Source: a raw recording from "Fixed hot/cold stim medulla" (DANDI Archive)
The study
The authors image calcium in live larval zebrafish by two-photon microscopy while the water flowing past is warmed and cooled, and ask how medulla neurons represent hot and cold. Optical planes were recorded one after another, each with its own run of the temperature sequence.

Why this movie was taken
It is one of many such planes (fish 91, plane index 8, 6 days post fertilisation, nac -/-; Elavl3-H2B:GCaMP6s), aimed at the medulla; neighbouring regions may be included. GCaMP6s sits in neuronal nuclei: each small spot is a nucleus, brighter when its neuron is active. One grey panel, 171 frames, each a 6.3 s average, 0-1068 s; 0.893 µm pixels. Approximate temperatures: 24.7 °C to 32 s; cooled to 19.9 by 81 s; 24.2 by 108 s; 28.9 by 167 s; 32.0 by 225 s, held to 310 s; 19.9 by 417 s, then 18.5 by 500 s; 24.2 by 552 s; 30.8 by 671 s; 26.0 by 814 s; 19.3 by 928 s; 27.0 by 1015 s; 25.4 by 1054 s; 27.5 at 1068 s. Averaging hides fast events. Fixed contrast, light smoothing; no motion or bleaching correction, so focal drift is possible; speckle is photon noise. The picture may be rotated or mirrored.

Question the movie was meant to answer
Does nuclear calcium fluorescence in this plane change with water temperature, and if so, where and when?

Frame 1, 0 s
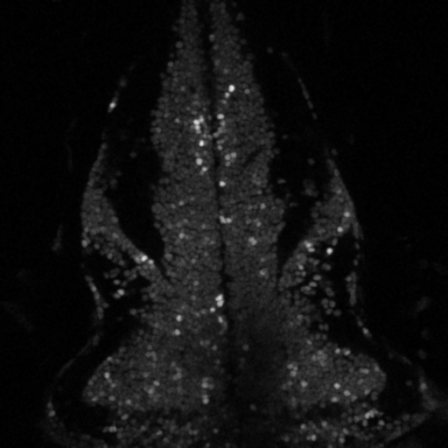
This is the hindbrain of a living larval zebrafish. Two columns of densely packed neurons flank the midline: the medulla tapers toward what is probably the spinal end, and the broad lobes at the other end are probably cerebellum and adjoining regions. Because GCaMP6s is confined to neuronal nuclei, the dark flanking zones are probably neuropil, fibre tracts or fluid spaces that contain few labelled nuclei.

In other work on larval zebrafish, sensory neurons of the trigeminal ganglia detect water temperature and drive hindbrain neurons. Neurons computing the rate of heating lie almost exclusively in the hindbrain, cold-excited neurons lie mainly in hindbrain and midbrain, and the hindbrain is also rich in neurons that follow behaviour rather than temperature (PMC10310322). Firing lets calcium into the neuron, and some of it reaches the nucleus, where it brightens GCaMP6s over seconds. The experiment asks which neurons follow heating, cooling or both. Since the fish is an ectotherm, temperature could also alter all its neurons, and the sensor, directly.

The water is now near 24.7 °C, before the first cooling. Most nuclei are dim, which fits low resting calcium. A minority are bright, notably clusters beside the midline in the tapering medulla, a tight group next to the midline nearer the broad lobes, and scattered lateral cells. These may be spontaneously active or simply express more sensor; one frame cannot tell.

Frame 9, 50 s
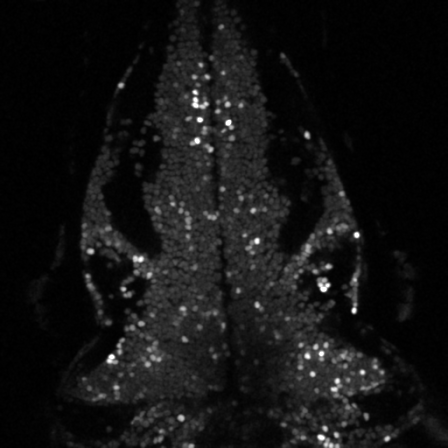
Cooling began at about 32 s, and more hindbrain neurons have since become active, most clearly in one broad, probably cerebellar, lobe. Several nuclei there brighten from 31 s on beside neighbours that were already lit, and most stay bright at 50 s. A tight lateral cluster and a cell at the hindbrain edge also brighten, but the cluster's rise started before cooling, so cold cannot be its only cause. One neuron near the midline dims over the same period, and most nuclei stay dim, so this is no uniform effect of temperature on the sensor.

The medulla takes part too. In the paramedian clusters several moderately lit neurons brighten as the water cools toward 23 °C, while the brightest already sit at the top of the display range, where any further rise would be hidden.

These neurons may be receiving cold-driven input, but spontaneous or movement-related firing could look the same; repeated coolings will test this. The plane shifts during the first 20 s and then drifts slowly, so the frames at 25 to 31 s are the better baseline and some cells may simply be coming into focus.

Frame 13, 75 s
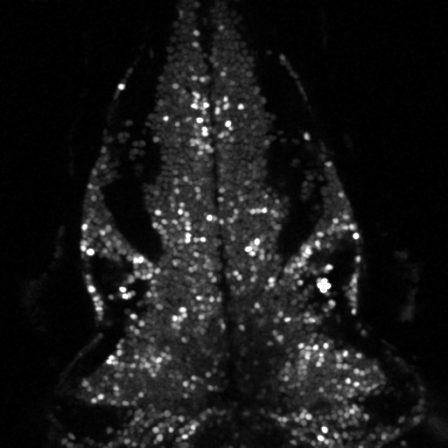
Cooling toward 20 °C now coincides with recruitment of neurons on both sides of the hindbrain. A few begin early: a tight group beside the midline and a row of cells at the same level brighten gradually from 57 to 63 s. Then, between 69 and 75 s, many more light up together, in the central hindbrain, the lateral cell bands, both broad lobes and beside the paramedian medulla clusters. The lateral cluster also keeps brightening.

Such near-synchrony suggests a shared input, probably cold-driven sensory signals reaching a threshold, or a swim or arousal event triggered by the cold; without a behaviour trace these look alike. Nuclear calcium lags firing, so the drive probably began seconds earlier. Most nuclei stay dim and a few fade, which argues against a purely direct temperature effect on the sensor. A slight focal shift near 69 s may reveal some cells, but many identifiable nuclei brighten in place.

The response is thus no longer confined to one lobe, as it seemed at 50 s.

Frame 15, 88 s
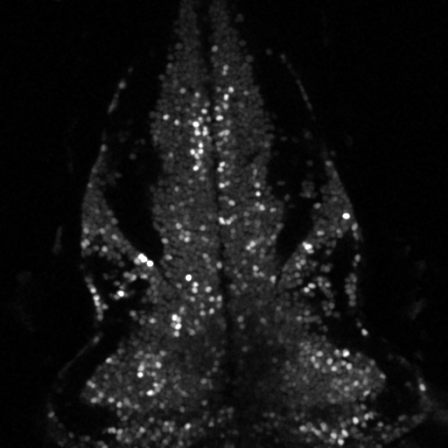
The widespread recruitment is already fading as cooling ends near 81 s. By 82 s, many neurons that had lit up together are dimmer in place, including the lateral cluster, the row of cells in the central hindbrain and much of both broad lobes. Their firing has probably fallen, letting nuclear calcium clear. Cooling stops and rewarming begins within these same few seconds, so the end of falling temperature, active quenching by warming, and a burst that ends by itself cannot be told apart here. A swim or arousal event could fade the same way.

Not all neurons follow: a small group between one broad lobe and the midline brightens slightly further by 82 s and remains lit at 88 s, as do cells at the inner tip of the lateral band on that side, so their activity may outlast the burst.

Between 82 and 88 s the tissue shifts in focus, replacing many nuclei, so the new bright cells along the midline and in the paramedian medulla cannot be read as responses to rewarming, nor can all the further dimming.

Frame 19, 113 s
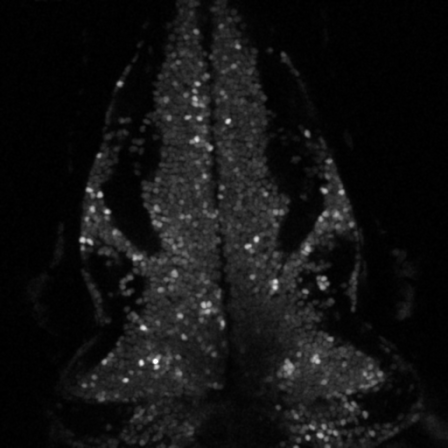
As the water rewarms from 20 to about 24 °C, much of the hindbrain falls quiet. Between 88 and 101 s, while the plane drifts gradually, many neurons that remain identifiable dim in place: the paramedian medulla clusters, the row beside the midline, and the group between one broad lobe and the midline. The number of strongly lit nuclei falls by about two thirds, and almost no medulla neuron brightens. That group's activity outlasted the burst only briefly. Fading over 6 to 12 s fits reduced firing followed by slow nuclear calcium clearance, whether cold-driven input or arousal is ending, although drift must add to it. It also suggests that much of the medulla clusters' brightness reflects calcium, not just high sensor expression.

The quieting is selective. One central neuron stays bright until 101 s, a few near the midline brighten by 101 s, and scattered lobe cells fluctuate. These few could be rewarming-sensitive or spontaneously active.

From 101 to 113 s the plane shifts again, exchanging nuclei. The medulla and lateral-band cells newly bright at 113 s therefore cannot be called warming responses.

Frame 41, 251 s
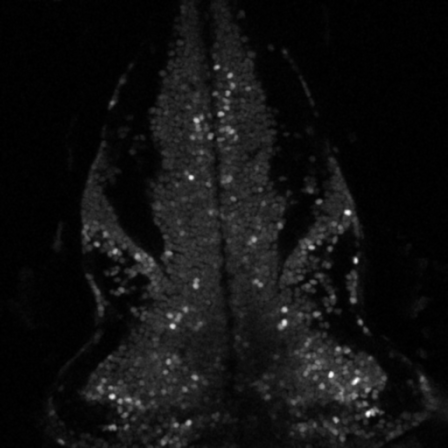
The second stage of heating, from 29 to 32 °C, ends in a burst of activity across the hindbrain. Warming came in two steps, with a pause near 29 °C from about 167 to 198 s, and through most of it medulla neurons stay quiet; at 207 s (about 30 °C) only scattered cells are bright. From 220 to 226 s, as the water reaches 32 °C, many neurons on both sides light up from the tapering medulla to the central hindbrain, then most are dim again by 239 to 251 s although the water stays hot. The burst is diffuse: it lifts a large share of medulla neurons modestly, whereas the cold-phase burst drove fewer of them much harder.

Steady heat alone therefore does not sustain this response. Neurons sensing the rate of heating, adaptation, or a heat-triggered swim or arousal event could each explain it. The fish probably moved earlier as well: at 170 s, as the first heating step ended, nuclei smeared and cells along the edges of the medulla were bright without a hindbrain-wide burst. Tissue blurs again at 214 s, just before the present burst.

Groups between the broad lobes and midline are lit from 176 s, at least on one side, and remain so at 251 s, so they may be warmth-driven or simply in focus in this plane. Focal shifts between 113 and 182 s prevent assigning earlier changes to warming.

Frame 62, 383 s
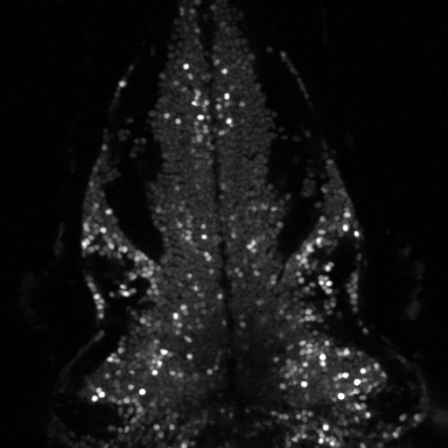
Cooling from 32 °C recruits neurons progressively across the lateral bands, both broad lobes and the paramedian medulla. From 339 to 383 s the plane drifts only slowly, and lobe and lateral-band nuclei brighten by 364 s (about 26 °C) and more by 383 s (about 24 °C), joined by a central row. Because this begins while the water is still warmer than at the start, falling temperature probably matters more than absolute cold for these early recruits. It resembles the first cooling but builds more gradually, favouring a cooling-driven input, though arousal remains possible. A few central cells bright at 339 s dim by 364 s, so the drive is not uniform.

Earlier, under constant 32 °C, many medulla neurons light up twice, at 270 s and again at 295 s, each time beside nuclei that were already in view and dim one frame before, and each time they are quiet again within a frame. Neither temperature nor heating rate was changing, so these bursts must come from something else. The plane jumps straight after each one, so brief swims during heat are plausible, as for the 226 s burst. The shift from 314 to 339 s exchanges nuclei, hiding how cooling responses began.

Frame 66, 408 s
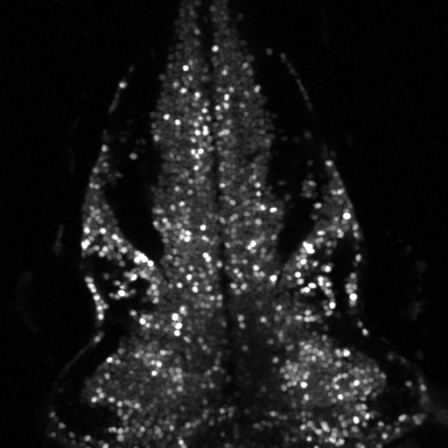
Cooling now drives the hindbrain through two stages: a slow build-up, then an abrupt, widespread recruitment. From 383 to 402 s (about 24 to 21.5 °C), paramedian medulla cells, central neurons and the inner tips of the lateral bands brighten gradually in place. By 408 s (about 21 °C), many previously dim neurons on both sides light up together through the medulla, central hindbrain and broad lobes. The plane is steady enough that refocusing cannot explain most of this.

The first cooling produced the same sequence, with its burst also near 21 °C, although that cooling began from 24.7 rather than 32 °C and had lasted about 40 s rather than 100 s. The burst may therefore need a cold threshold, while the early recruits respond to falling temperature; this refines the 383 s emphasis on falling temperature. A cold-triggered swim or arousal could still be the link. A few lobe and lateral-band cells dim meanwhile, and many nuclei stay dim, arguing against a uniform effect on the sensor.

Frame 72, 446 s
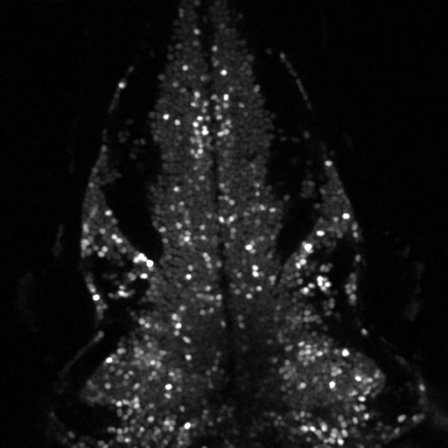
The widespread burst is subsiding while the water stays cold. Recruited neurons remain bright to about 421 s, then many dim in place over the next 25 s in the medulla, central hindbrain and lateral bands, with the plane nearly steady. Cooling slowed sharply near 417 s, from about 0.11 to 0.02 °C/s, with the water still drifting below 20 °C, so a cold threshold cannot by itself sustain this activity. Neurons driven by falling temperature would lose input now, with nuclear calcium clearing late; adaptation or a waning swim or arousal state would look similar. After the first cooling, rewarming could have helped end the burst; here it plays no part.

The paramedian medulla clusters and inner tips of the lateral bands keep many bright cells, so they may carry a more sustained cold signal or adapt more slowly. A few lobe neurons rise against the trend: one is bright from about 427 s, another only at 446 s. These could be late cold responses or spontaneous firing.

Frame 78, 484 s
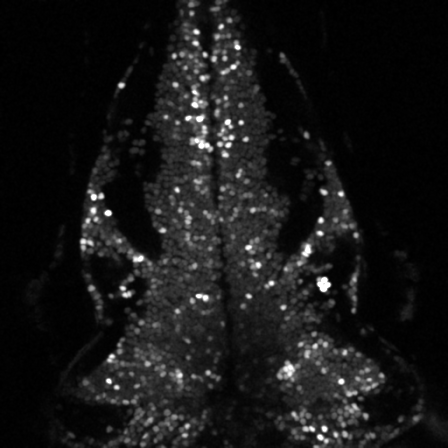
While the water creeps from about 19.5 toward 18.5 °C, hindbrain activity levels off rather than dying away, and local groups of neurons activate on separate schedules. Groups at the inner margins of both broad lobes light up together at 452 s and then weaken. At 471 s both rise again, one much more strongly, and that side is still bright at 484 s. Temperature is barely changing, so a shared intermittent input, perhaps linked to swimming or arousal, could drive them, but cold itself may permit or add to it. They lie some 50 µm further from the medulla than the pairs lit during heat, so they are probably different neurons.

The central hindbrain keeps quietening while the tapering medulla holds many bright cells. This suggests that some neurons respond briefly to cooling and others signal cold for longer, although a different plane is now in view.

The tight lateral cluster brightens from 452 to 471 s and stays bright, without an equally strong partner on the other side. The plane moves back toward that of the first cooling over the same period, so refocusing explains part of the rise. Two neurons in the central row also strengthen.

The drift, spread over 446 to 478 s, exchanges nuclei. Some medulla cells on one side light up by 452 s, before most of it, but later ones may simply have come into focus.

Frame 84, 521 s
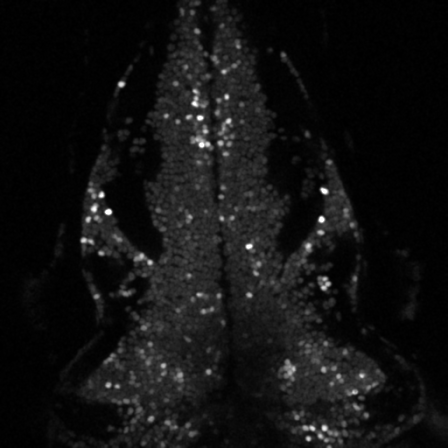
Rewarming now quiets many neurons that had stayed active in the coldest water. While the water creeps to 18.5 °C, bright cells in the tapering medulla, central hindbrain and lateral bands hold until about 503 s. Warming starts near 500 s, and from 509 to 521 s (about 19.5 to 21 °C) many dim in place, so that by 521 s about 70% fewer neurons are strongly lit than at 503 s. The tight lateral cluster also falls, supporting a cold-driven response over spontaneous firing.

The water is still no warmer than when the cooling burst began, yet activity collapses. Absolute temperature therefore does not set this activity; its direction of change matters too. Cold-driven input is probably being withdrawn or actively suppressed by warming, with nuclear calcium clearing over seconds; fading arousal remains possible.

The quieting is selective: some paramedian medulla cells, several lateral-band neurons and one central neuron stay bright, so they may encode something other than cold or clear calcium slowly. The inner-lobe group on one side dips by 496 s, before warming, recovers by 509 s and then fades with the rest, so an intermittent drive adds to whatever warming removes.

Slight focal drift after 509 s may explain some losses and the nuclei emerging beside the central row, but not the dimming of cells that remain identifiable.

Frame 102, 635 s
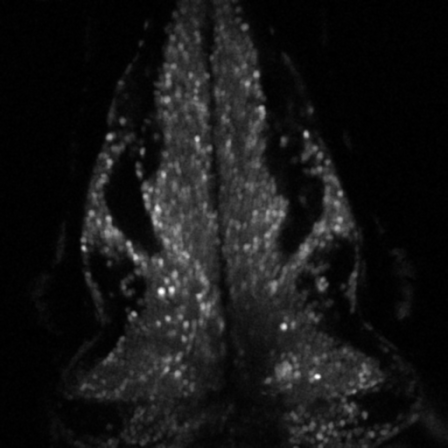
A quiet spell at constant temperature ends in a hindbrain-wide burst just as heating begins. From 552 s the water holds near 24.5 °C, and the medulla, central hindbrain and lateral bands stay mostly dim, among the quietest stretches so far. Heating starts near 630 s, and by 635 s (about 25 °C) many neurons on both sides are bright. Streaking of nuclei along the body axis shows that the fish probably moved, and an accompanying focal shift hides cell identities, though neither would readily raise brightness across so much tissue. The burst at 226 s came at 32 °C, at the end of a heating step, so a fixed heat threshold cannot explain both. Detection of warming onset, or a swim or arousal event that it prompts, fits better.

The plane leaves and only partly returns between 540 and 616 s, limiting comparison. A central group still lit at 540 s (about 23 °C) has fallen quiet, while lobe cells on both sides have brightened; with temperature constant, they are probably spontaneously active or newly in focus rather than responding to warmth. Several paramedian medulla cells look alike at both times. Their steady brightness weakens a simple cold-coding role and reopens high sensor expression or tonic firing for those cells.

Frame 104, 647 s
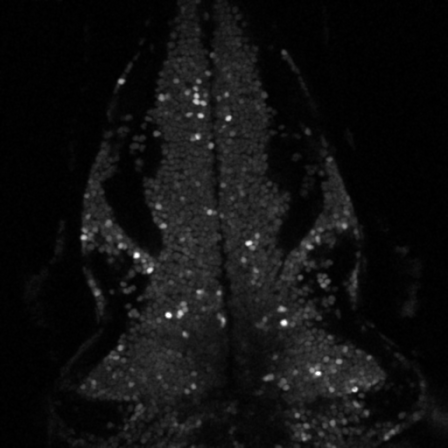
The hindbrain-wide burst is over within about 12 s, although the water keeps warming, from roughly 25.5 to 27 °C at a nearly constant rate. Neither temperature nor heating rate has fallen, so neurons faithfully reporting either should have stayed active. A brief swim or arousal event, perhaps prompted by the start of heating, therefore explains the burst better, though a response to warming onset with rapid adaptation remains possible.

Between 635 and 641 s the plane jumps back and nuclei become sharp again, so that drop in brightness is partly refocusing. From 641 to 647 s the plane is steadier, and nuclei in the lateral bands, medulla edge, central hindbrain and one broad lobe dim in place, as expected when firing stops and nuclear calcium clears. The paired groups between the broad lobes and midline peak on both sides at 641 s and then weaken, as if sharing the same brief input.

Some neurons do not follow. Many paramedian medulla cells, a central pair and a few lobe cells remain bright, so they may be tonically active, warmth-driven or rich in sensor. A neuron at the inner tip of one lateral band appears brighter at 647 s, but a small focal shift could reveal it.

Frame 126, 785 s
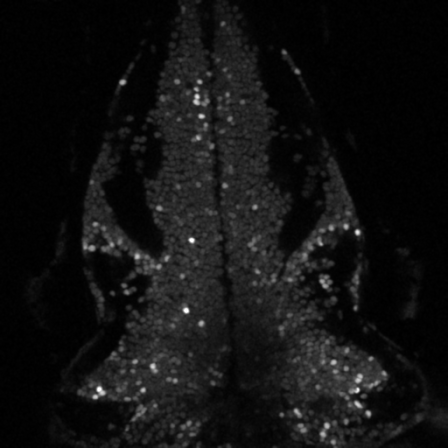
Many hindbrain neurons fire in repeated bursts while the water is held hot, near 31 °C, from 671 to 742 s. Medulla and central neurons on both sides light up strongly at 691 s, are mostly dim by 716 s, and light up again at 729 s and, after a partial lull, at 741 s. The same plane is largely in view at 691, 716 and 741 s, so refocusing cannot explain the cycle. Temperature is essentially constant, so neither its level nor its rate accounts for the silences between bursts; intermittent swimming or arousal, probably promoted by warmth, fits better. Nuclei blur slightly at 729 s, hinting at movement. One broad lobe joins the first burst more strongly than the other.

The paired cells between that lobe and the midline stay bright from 672 to about 760 s, showing a different, more sustained drive here, perhaps from heat itself.

Cooling begins only at 742 s, and by 785 s the water is near 28 °C with the medulla quiet. The plane shifts before 672 s and moves again by 760 s, so the second cluster of bursts' decay and the outer-lobe cells bright at 785 s cannot be firmly tied to cooling. At 785 s one paramedian medulla cluster again looks as bright as at 647 s, favouring tonic firing or high sensor expression for those cells.

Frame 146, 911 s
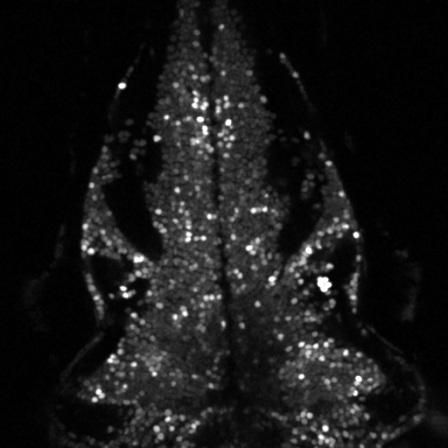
A third rapid cooling recruits the hindbrain again, as a build-up followed by a widespread rise near 21 °C. First, as the water cools from 28 to 26 °C, a modest set of lobe neurons brightens up to about 804 s and fades by 823 s, when cooling slows to a drift. Activity that fades once the water stops cooling quickly, at a temperature above the starting level, fits a response to the rate of cooling rather than to cold. Medulla and central neurons stay mostly quiet down to 24.4 °C.

Rapid cooling starts near 873 s. Between 867 and 892 s (about 24.6 to 22.6 °C), the tight lateral cluster, a row of lobe cells, central neurons and paramedian medulla cells brighten. By 911 s (about 21 °C), many more light up on both sides, while many nuclei stay dim.

This cooling runs at about 0.09 °C/s, close to the other two, so it cannot separate temperature from rate. It does repeat the first cooling in starting point, duration and outcome. A cold-triggered swim or arousal could still relay the burst. The lateral cluster's repeated strong response makes it a good cold-responsive candidate.

Slow focal shifts around 804 to 880 s may hide early cooling responses and add to the first brightening, because the plane is returning to that of the first cooling, but the cluster and lobe row keep brightening in place.

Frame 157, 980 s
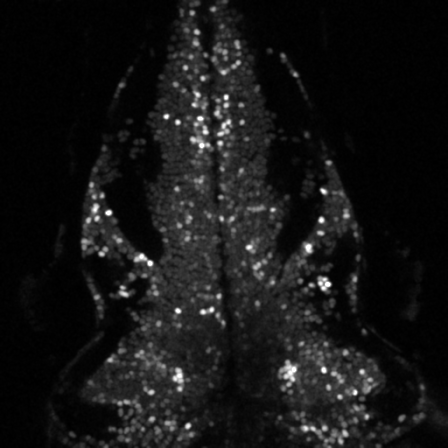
The third cold burst peaks as rapid cooling ends and partly subsides while the water stays cold; the rest collapses when warming begins. More neurons in the central hindbrain and broad lobes are bright at 924 s (just under 20 °C), then many dim in place over the next 25 s although the water holds near 19 °C. The central hindbrain falls furthest, whereas the tapering medulla dips and then regains many bright cells by 974 s. As in the second cooling, one part of the response follows falling temperature or adapts, and another persists in steady cold, though refocusing may reveal some medulla cells.

Warming starts at about 973 s. By 980 s, with the water still near 19 to 20 °C, bright cells are dimming in the medulla, central hindbrain and lateral cluster. Loss of activity at a temperature that had just sustained it argues that warming itself withdraws or suppresses the drive, although a waning arousal state would look similar.

The inner-lobe groups strengthen during the cold hold, on both sides by 967 s, and are still strong at 980 s. They rise before warming, so warming does not drive them; sustained cold or an intermittent shared input could.

The brightest paramedian medulla cells remain lit, but many neighbours were recruited by cold, so tonic firing or high sensor expression can explain only a few of them.

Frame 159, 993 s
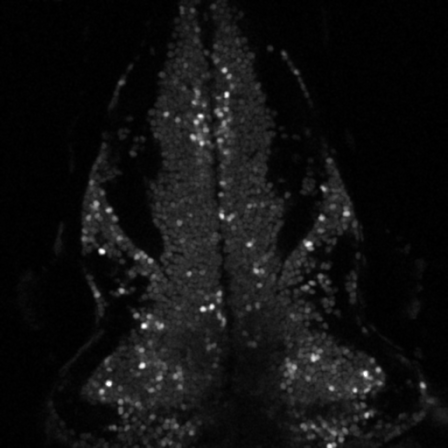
Hindbrain activity keeps falling as the water warms from about 19.5 to 22 °C, but a focal shift limits how much of this can be called reduced firing. The quieting began before the shift, with many cells dimming in place by 980 s, so withdrawal of cold-driven activity is probably real. The shift is under way by 986 s and exchanges many nuclei by 993 s, so the loss of most bright cells in the tapering medulla, and of the tight lateral cluster, cannot be wholly tied to warming.

The inner-lobe groups weaken on both sides, still clearly lit at 986 s but much dimmer by 993 s. If this is real, they lose their drive as the cold ends, like much of the hindbrain, although a waning intermittent input would look the same. Inner-tip cells of one lateral band also dim, while those on the other side hold up better.

A central pair and some paramedian medulla cells stay bright, probably through tonic firing, slow calcium clearance or high sensor expression. A few lobe neurons and cells beside one lobe emerge; they may be warming-sensitive or merely newly in focus.

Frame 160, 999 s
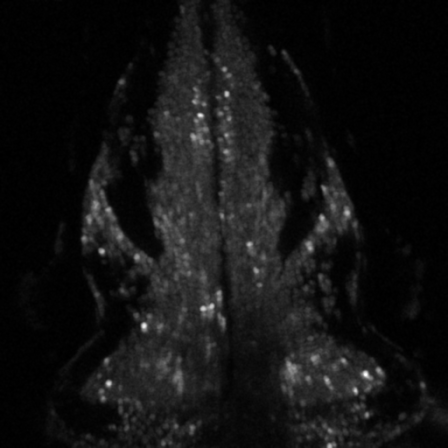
The fish probably moves during this interval, as the water warms from about 22 to 23 °C. Nuclei streak along the body axis and blur, most clearly in the central hindbrain and inner parts of the broad lobes. A swim or struggle is likely, though slower tissue drift within the 6.3 s average could also smear them.

No strong hindbrain-wide burst accompanies the smear, unlike at 635 s. This supports the earlier view that smearing alone does not create such a burst. Nuclear calcium lags firing, however, so any movement-linked activity may not yet be visible.

Patches along the inner margins of both broad lobes look brighter, as do faint streaks in the central hindbrain, mainly on one side. Renewed intermittent input could explain this, but so could mixing of focal planes. The weakening of bright midline cells in the medulla is equally uncertain. A central pair and several paramedian medulla cells remain bright, again suggesting tonic firing or high sensor expression.

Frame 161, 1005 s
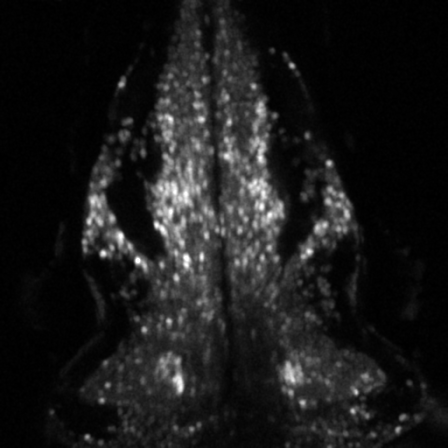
A new hindbrain-wide burst follows the onset of the probable movement within one frame, as the water warms rapidly through about 25 °C. Neurons on both sides light up together along the outer medulla, across the central hindbrain and in the lateral bands, and the medulla's overall signal nearly doubles. The order fits a swim or struggle whose firing appears late because calcium takes seconds to build up in nuclei; motor commands, sensory feedback or arousal could all contribute.

The burst comes near the starting temperature and close to that of the 635 s burst, both during active heating and both with movement, while the bursts at 226 and 691 to 741 s came near 31 to 32 °C. This rules out one fixed heat threshold; rising temperature may instead have prompted the movement.

The inner-lobe groups strengthen on both sides, supporting shared, perhaps movement-linked, input. Much of the lobes' outer tissue joins only weakly, so recruitment is regional.

The plane has shifted again and nuclei remain elongated, so the fish may still be moving, and the loss of the central pair and several bright paramedian and lobe cells is not evidence of silencing. Refocusing alone would hardly brighten so much tissue.

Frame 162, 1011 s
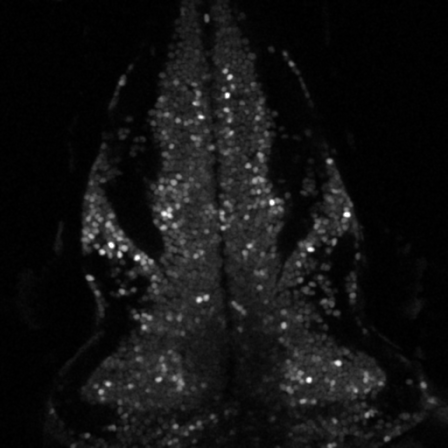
The hindbrain-wide burst collapses within one frame while the water keeps warming at the same rate, from about 25 to 26 °C. As after the 635 s burst, activity ends without any fall in temperature or heating rate, so a brief movement or arousal event explains it better than steady warmth coding.

The nuclei are round and sharp again and the plane has shifted, so the fish has probably stopped moving. Nuclear GCaMP6s usually clears over several seconds, so so steep a drop is probably partly refocusing, and the plane change may also have exaggerated the burst at 1005 s.

The inner-lobe groups weaken on both sides, as expected if shared input has ended. Clusters at both outer medulla edges and cells in the lateral bands remain moderately bright, perhaps from residual calcium or continued firing. A central pair is bright again a few micrometres from its earlier position; if these are the same cells, their absence at 1005 s was a focus change rather than silencing.

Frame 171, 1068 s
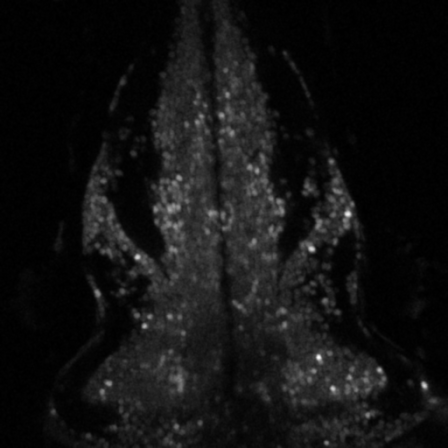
The hindbrain settles after its last burst, then appears to be recruited again with another probable movement. By 1018 s, cells at the outer medulla edges and in both broad lobes dim, supporting residual calcium rather than continued firing; one lateral band stays bright longer. The plane then shifts markedly by 1043 s, so the newly bright medulla column, midline pair and lobe-edge cells are not clear temperature responses. From 1043 to 1055 s the plane is fairly steady and most neurons stay quiet as the water cools to 25.4 °C, as expected if widespread recruitment needs colder water.

At 1068 s, with the water warming again from 25.4 to about 27.5 °C over some 14 s, nuclei smear while outer medulla and lateral-band neurons on both sides are moderately bright. A warming-promoted swim or arousal is plausible, but refocusing contributes and the recording ends before any delayed calcium rise.

Overall, activity does change with temperature: all three coolings bring widespread recruitment near 21 °C, part of it outlasts the cooling in steady cold, and rewarming ends it. Warm-phase bursts are irregular and probably linked to movement or arousal.

